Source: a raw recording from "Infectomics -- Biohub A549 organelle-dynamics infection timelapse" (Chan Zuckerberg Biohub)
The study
Live A549 human lung adenocarcinoma cells carrying fluorescent reporters were imaged in 3D over time on Mantis, a label-free and light-sheet microscope. Three conditions were filmed with these markers, 81 fields each: uninfected (well B2), dengue virus at MOI 5 (B3) and Zika virus at MOI 5 (B4).

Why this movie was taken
It is one of the dengue fields (B3), part of a systematic collection and not chosen for any event. Left: fluorescence, green = CAAX-mScarlet (plasma membrane), magenta = H2B-IFP (nucleus). Right: label-free phase of the same field, one plane. There are 11 frames, 120 min apart, from 5 h to 25 h after infection (taking the archive's 'hours post perturbation' as the first frame); 0.260 µm per pixel. Fluorescence is a projection that may not span the cells' whole depth, reduced in size, with gamma 0.7 and fixed contrast; the brightest parts can saturate. Bleaching, drift and focus are uncorrected. No channel reports which cells are infected. Fields of one well may overlap and are not independent replicates.

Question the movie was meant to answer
What, if anything, changes in the shape, membrane, nuclei and number of cells in a dengue-exposed well over this period, compared with uninfected and Zika wells?

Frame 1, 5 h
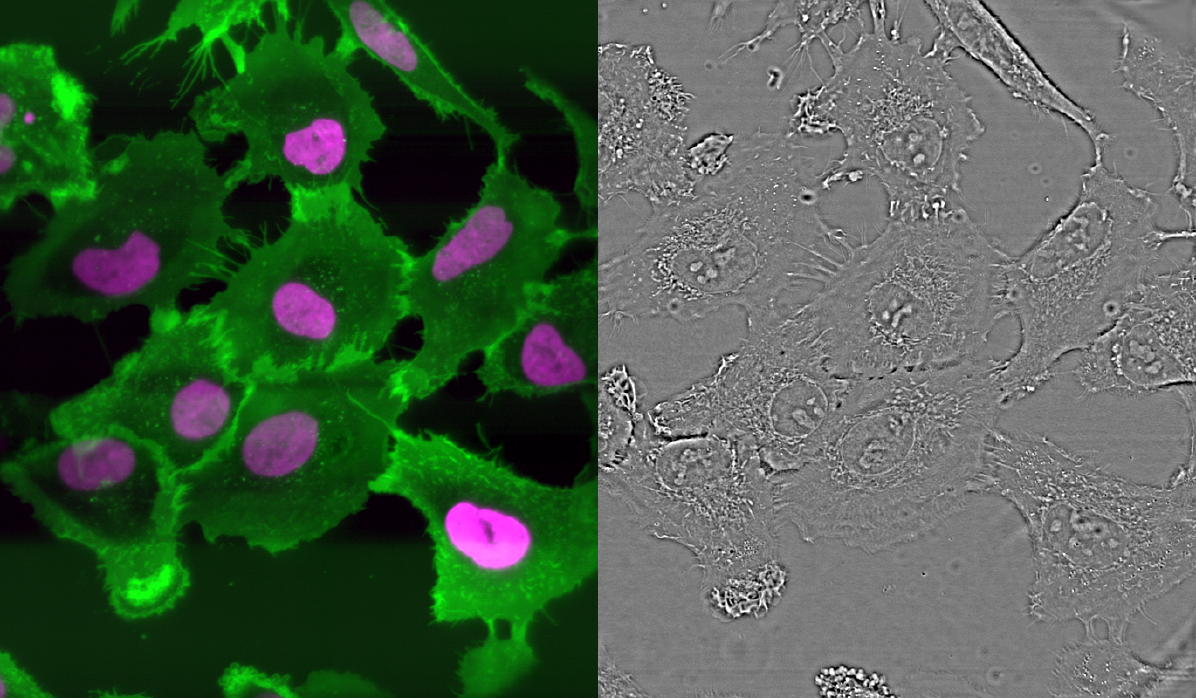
These A549 cells, an epithelial line from a lung adenocarcinoma, grow as a loose, migratory sheet. Each spreads by actin-driven protrusion, grips the substrate and holds its neighbours through adhesive contacts. CAAX-mScarlet is a lipid-anchored reporter that outlines the plasma membrane and some internal membranes, while H2B-IFP marks chromatin. In other work, dengue virus enters by endocytosis, fuses from acidified endosomes, and translates and copies its RNA on remodelled ER, with new virions typically appearing from about half a day onward. The experiment asks whether this cytoplasmic takeover alters cell shape, membranes, nuclei or survival.

At 5 h the cells look healthy and well attached. They lie flat, with spiky contacts bridging neighbours and fine fibres spanning gaps. Most nuclei are smooth, in interphase, with clear nucleoli in phase and granular organelles, probably largely mitochondria, around them. Small CAAX puncta are probably endocytic or secretory vesicles. One cell gathers membrane into a ruffled, bright cup at the end of an extension, probably an active protrusion. A cell at the upper left edge carries a small separate chromatin body, possibly a micronucleus, which is common in cancer lines. Reporter levels vary between cells, most likely from expression differences. Nothing here identifies which cells are infected.

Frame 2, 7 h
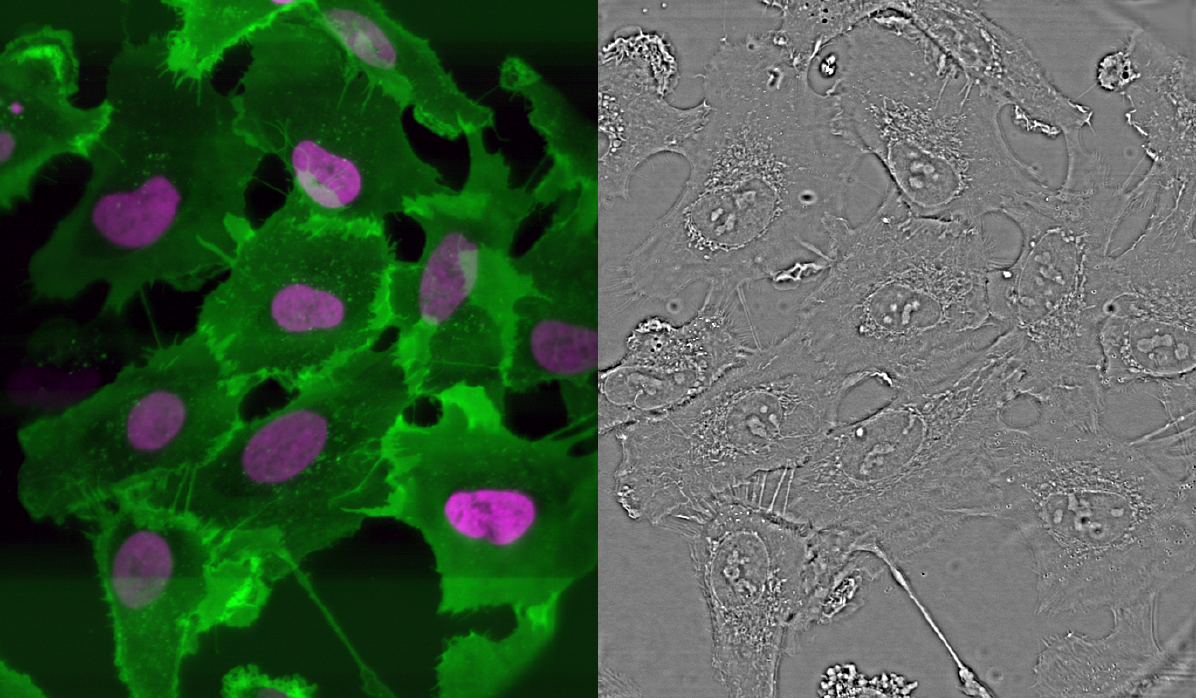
The cells are mainly migrating and rearranging their contacts. The lower-left cell has moved furthest: its nucleus has travelled more than one nuclear length and now lies about where the membrane cup was, which supports reading the cup as a leading protrusion. Its neighbour has shifted into the vacated space, and parallel threads between this cell and the sheet are probably retraction fibres, left where adhesions have not yet let go. A ruffled lobe persists at its side, beside a long thin process that could be a trailing tether or a new protrusion.

The strongly labelled cell on the right spreads a broad lamella toward its neighbours. CAAX edges now cross two nuclei, suggesting that neighbouring cells slide over or under one another. A reporter-poor cell, clear in phase but faint in fluorescence, also enters at the left.

Nucleoli remain distinct and no division or death is evident. The separate chromatin body persists, supporting a micronucleus. Nothing here is specific to dengue; ordinary A549 motility could explain it all.

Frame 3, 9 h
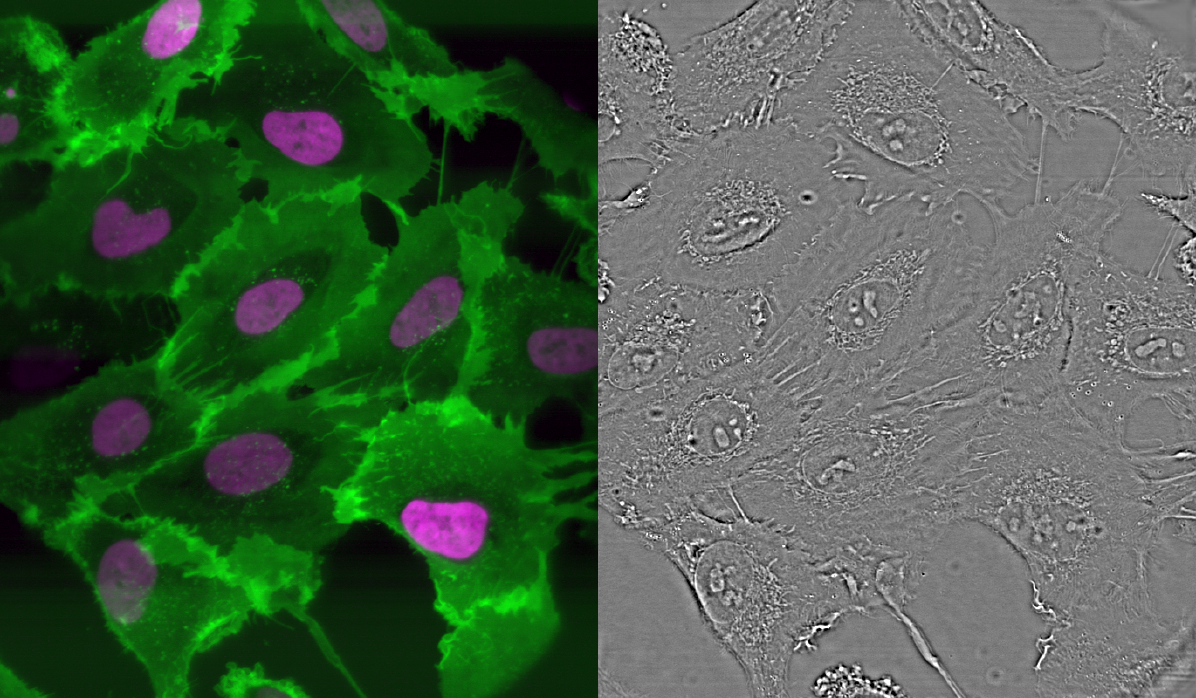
The sheet is closing up: cells spread into the spaces between them and shift their positions, so gaps beside the central cells are now mostly covered by membrane. The strongly labelled cell moves toward its neighbours, its nucleus following and its advancing edge ending in a spiky, CAAX-rich tip. Its upper surface has gained many short streaks and puncta, perhaps microvilli or small ruffles, or vesicles. The central cell leaves parallel fibres at its edge, matched in phase, fitting adhesions under tension or retraction.

A bright cell migrates in from the top, its nucleus travelling more than one nuclear length, while the reporter-poor cell on the left flattens and spreads. Membrane edges have cleared the two nuclei they crossed at 7 h, supporting transient overlap.

The upper-left nucleus, already indented on this side at 5 h, has deepened its notch into a kidney shape facing a cap of granular organelles. A dent this early points to centrosomal organelles or traction rather than to ER already remodelled by dengue. Nucleoli persist, with no visible division or death.

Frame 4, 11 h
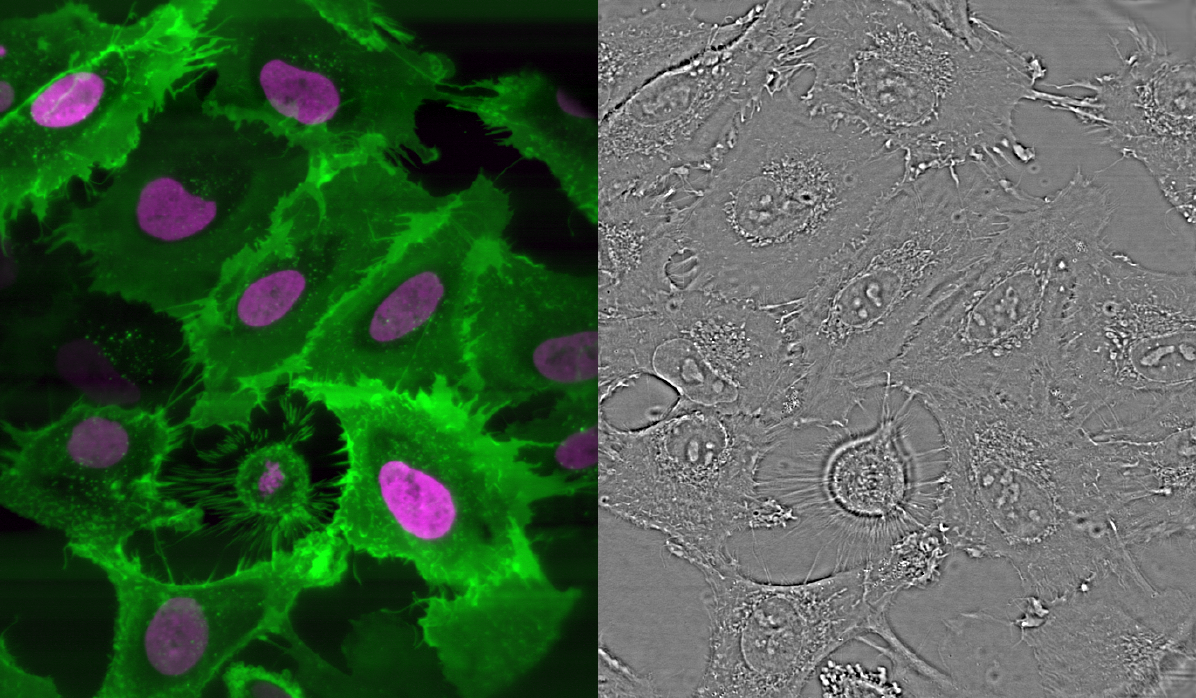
The cell below the centre has most likely entered mitosis. Flat and in interphase at 9 h, it is now a compact sphere, with its smooth nucleus replaced by a small, ragged clump of condensed chromatin lacking a visible nuclear outline or nucleoli. That fits prometaphase or early metaphase. As in other adherent cells, rounding probably combines loosened focal adhesions, cortical actomyosin tension and osmotic pressure, making room for the spindle. CAAX-labelled retraction fibres radiate to its former footprint, where they can keep it anchored and guide respreading. Apoptosis is less likely without obvious blebs or chromatin fragments, but the next frame must decide. Entry into mitosis would show this cell can still cycle, though its infection status is unknown.

Neighbours border the vacated space with concave edges. The strongly labelled cell's dented nucleus has become oval, so such deformation is reversible. The upper-left nucleus keeps a shallower notch beside clustered CAAX puncta, favouring Golgi or recycling endosomes near the centrosome, without excluding remodelled ER.

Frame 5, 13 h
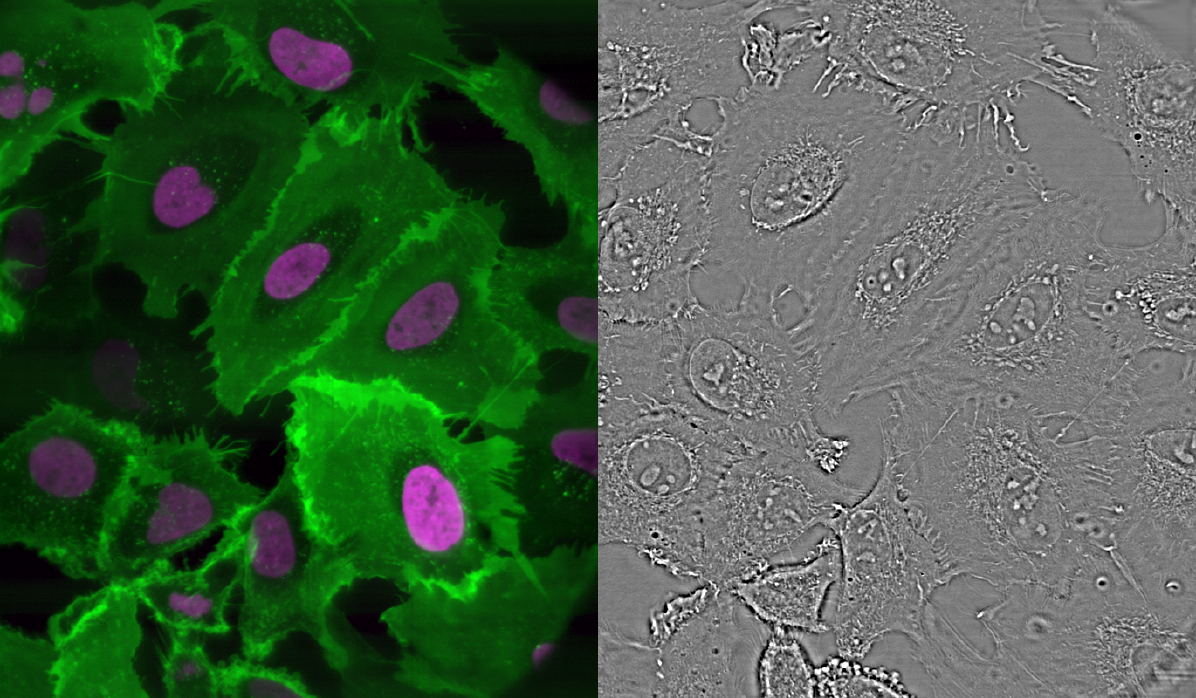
The rounded cell has most likely completed mitosis, which argues against the apoptotic reading. Its ball and fibre halo are gone, and two flat cells with modest, similarly labelled H2B nuclei flank its former place. Anaphase and cytokinesis fell between frames, so this pairing is inferred. Rebuilt nuclear envelopes and visible nucleoli suggest early G1, with adhesions reassembling as the daughters spread.

The bottom cell, in interphase or perhaps early prophase at 11 h, has probably divided too: in its place sit two small, phase-bright cells with compact chromatin, fitting telophase or very early G1. Dengue exposure has therefore not stopped division across this field, though infection of these cells is unknown.

At the upper left edge, several rounded chromatin bodies are visible. They probably belong to the cell with the suspected micronucleus, now further into view, and suggest a multilobed or multimicronucleated nucleus from faulty segregation. Fragmentation in death remains possible, but no blebbing is evident. The kidney-shaped nucleus keeps its notch.

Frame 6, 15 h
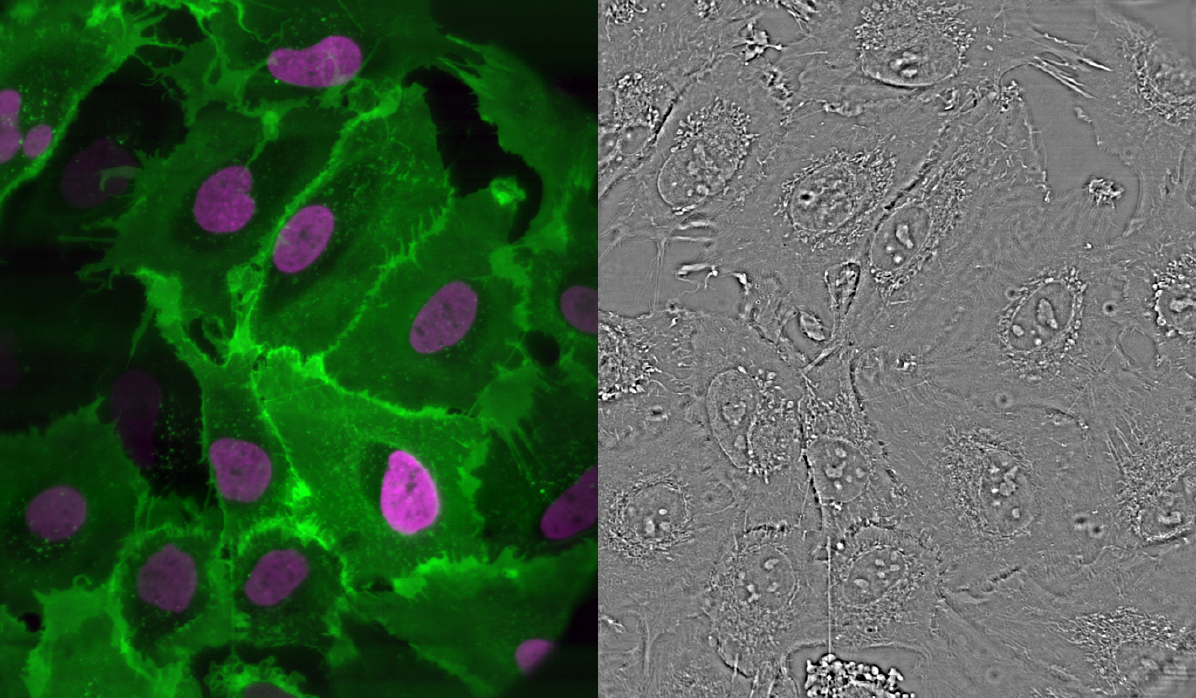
The newest daughters are probably respreading as the sheet tightens. Where two small, phase-bright cells lay at 13 h, two rounded cells with matching H2B levels now sit side by side, ringed by CAAX-rich ruffles. Their nuclei hold decondensed chromatin and several distinct nucleoli, fitting G1 after a successful division. Crowding makes the pairing uncertain: their H2B would also suit the earlier pair of daughters, and one nearby nucleus from 13 h can't be confidently placed.

Between and above them, a neighbour, perhaps one of the earlier daughters although its H2B is now brighter than theirs was, has become elongated. It reaches a branched process up to the central cells and trails a straight thread, probably a retraction fibre. The strongly labelled cell's broad fringe has narrowed to a thin border where it meets neighbours, suggesting that contact restrains protrusion. Its nucleus is now teardrop-shaped, and the top nucleus is bean-shaped, probably under traction or crowding.

The multilobed nucleus persists in a spread cell, weakening the death explanation. The beaded, phase-bright cell at the bottom edge has kept this bubbly, CAAX-rimmed surface since 5 h with a faint, unfragmented nucleus, so it is stably attached and ruffled or blebbing, not newly rounding. No clear dengue effect is visible.

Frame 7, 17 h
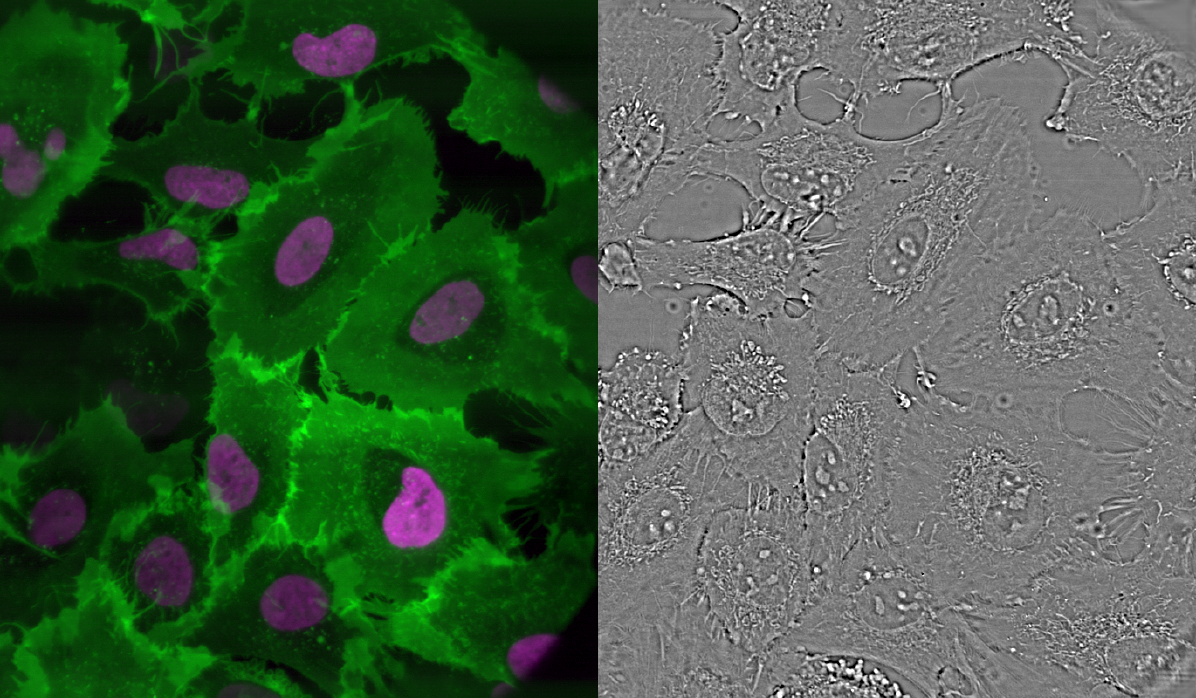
The cell with the notched nucleus has most likely divided between frames. Two cells of similar CAAX and H2B levels now occupy its place, their nuclei elongated, and membrane fibres cross the narrow gap between them. Mitosis itself was missed, so arrival of one cell from the left remains possible. If this pairing is right, the notch did not prevent division, weakening but not excluding pressure from dengue-remodelled ER.

The lower pair of daughters has flattened and lost its ring of ruffles, fitting continued G1 spreading. Their elongated neighbour has withdrawn its branched process and thread, so these were transient.

The sheet has also reopened: gaps with concave edges and bridging fibres separate the new pair from the top cell, and others lie beside the strongly labelled cell. Division and contractile pulling probably account for them. That cell's nucleus is notched again, beside a CAAX-poor region overlapping granular cytoplasm, perhaps crowded organelles or ER. Its earlier dent resolved, so this is not a specific dengue sign.

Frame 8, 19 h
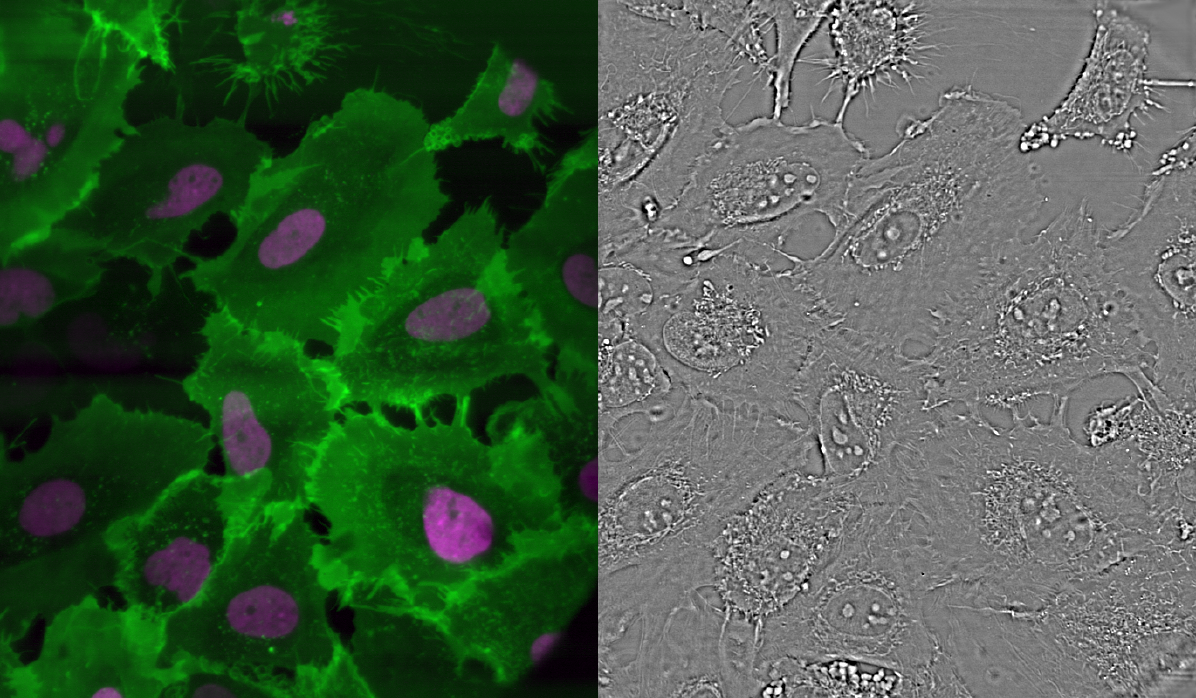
The sheet is pulling apart along its upper border, most likely because the broad top cell has rounded up for mitosis. Its place is mostly bare, and what remains is a compact, phase-bright cell bristling with CAAX-labelled retraction fibres and holding a small, bright, ragged chromatin clump. This closely resembles the cell that rounded at 11 h. The clump's H2B is too bright for the faintly labelled neighbour that lay close by. Early death cannot be excluded without a clear metaphase plate, although no chromatin fragments are visible. The upper-right cell has also contracted, keeping a smooth interphase nucleus, a straight tether and a beaded edge, which fits failed adhesion or retraction.

The lower cell of the suspected sister pair has probably migrated left, leaving threads behind; this fits either separating daughters or a passing cell. The strongly labelled cell's nucleus has lost its notch again, confirming reversible deformation, while taut strands now span gaps to its upper neighbour. Dengue could contribute to these retractions, but ordinary contractility and mitosis could explain them.

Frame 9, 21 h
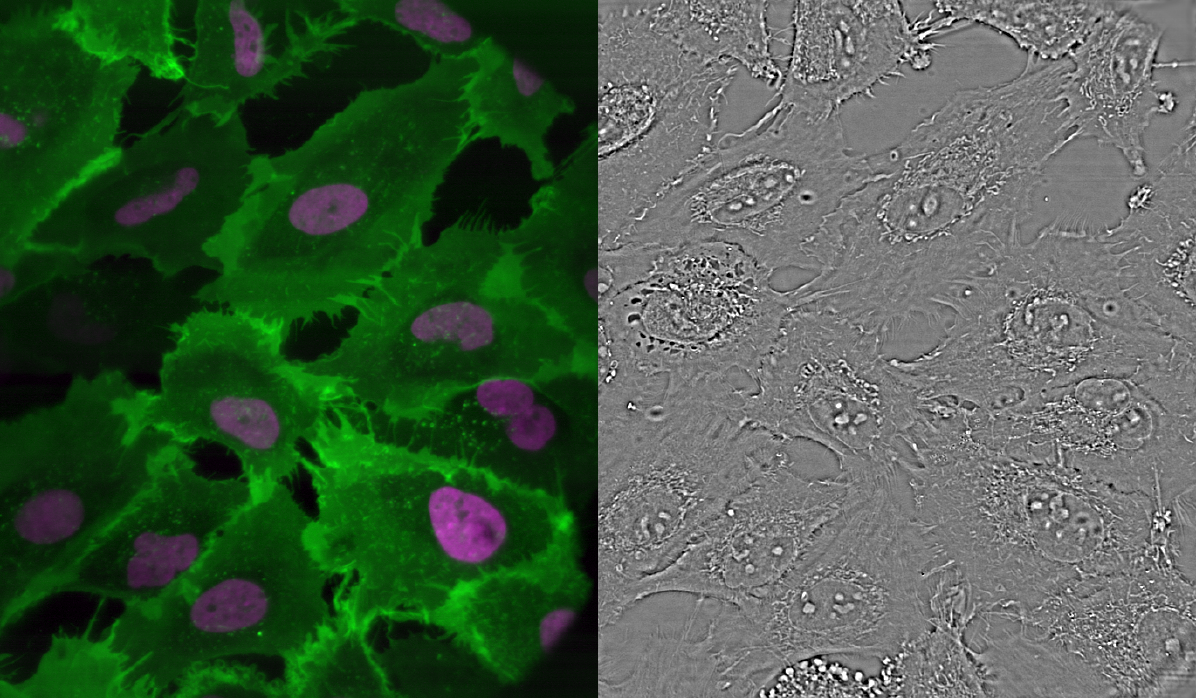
The compact cell at the top has most likely divided, making early death unlikely. A flat cell with an elongated nucleus and clear nucleoli now occupies its region, and another lies further along the top edge. The two nuclei have nearly equal H2B, each a little under half of what the top cell held before rounding, as sister nuclei should. Fibres reach into the space between them, fitting daughters moving apart, but division was missed and the second cell may have migrated in.

Around the central cell, traction has opened gaps bordered by concave edges and CAAX-rich fibres. A cell below it has changed its nucleus from tapered to oval as its lower neighbour's overlapping edge withdrew. That neighbour has flattened, and its nucleus is more deeply lobed. The cell above the strongly labelled one has a newly notched nucleus facing granular organelles.

A cell with two overlapping nuclei has probably entered from the right edge; it may be binucleate, or have one bilobed nucleus.

The reporter-poor cell has thickened, with dark, round perinuclear bodies in phase, probably fluid-filled vacuoles. Dengue stress, macropinocytosis or endosomal swelling could produce them. This is a candidate effect in one cell, not evidence of infection.

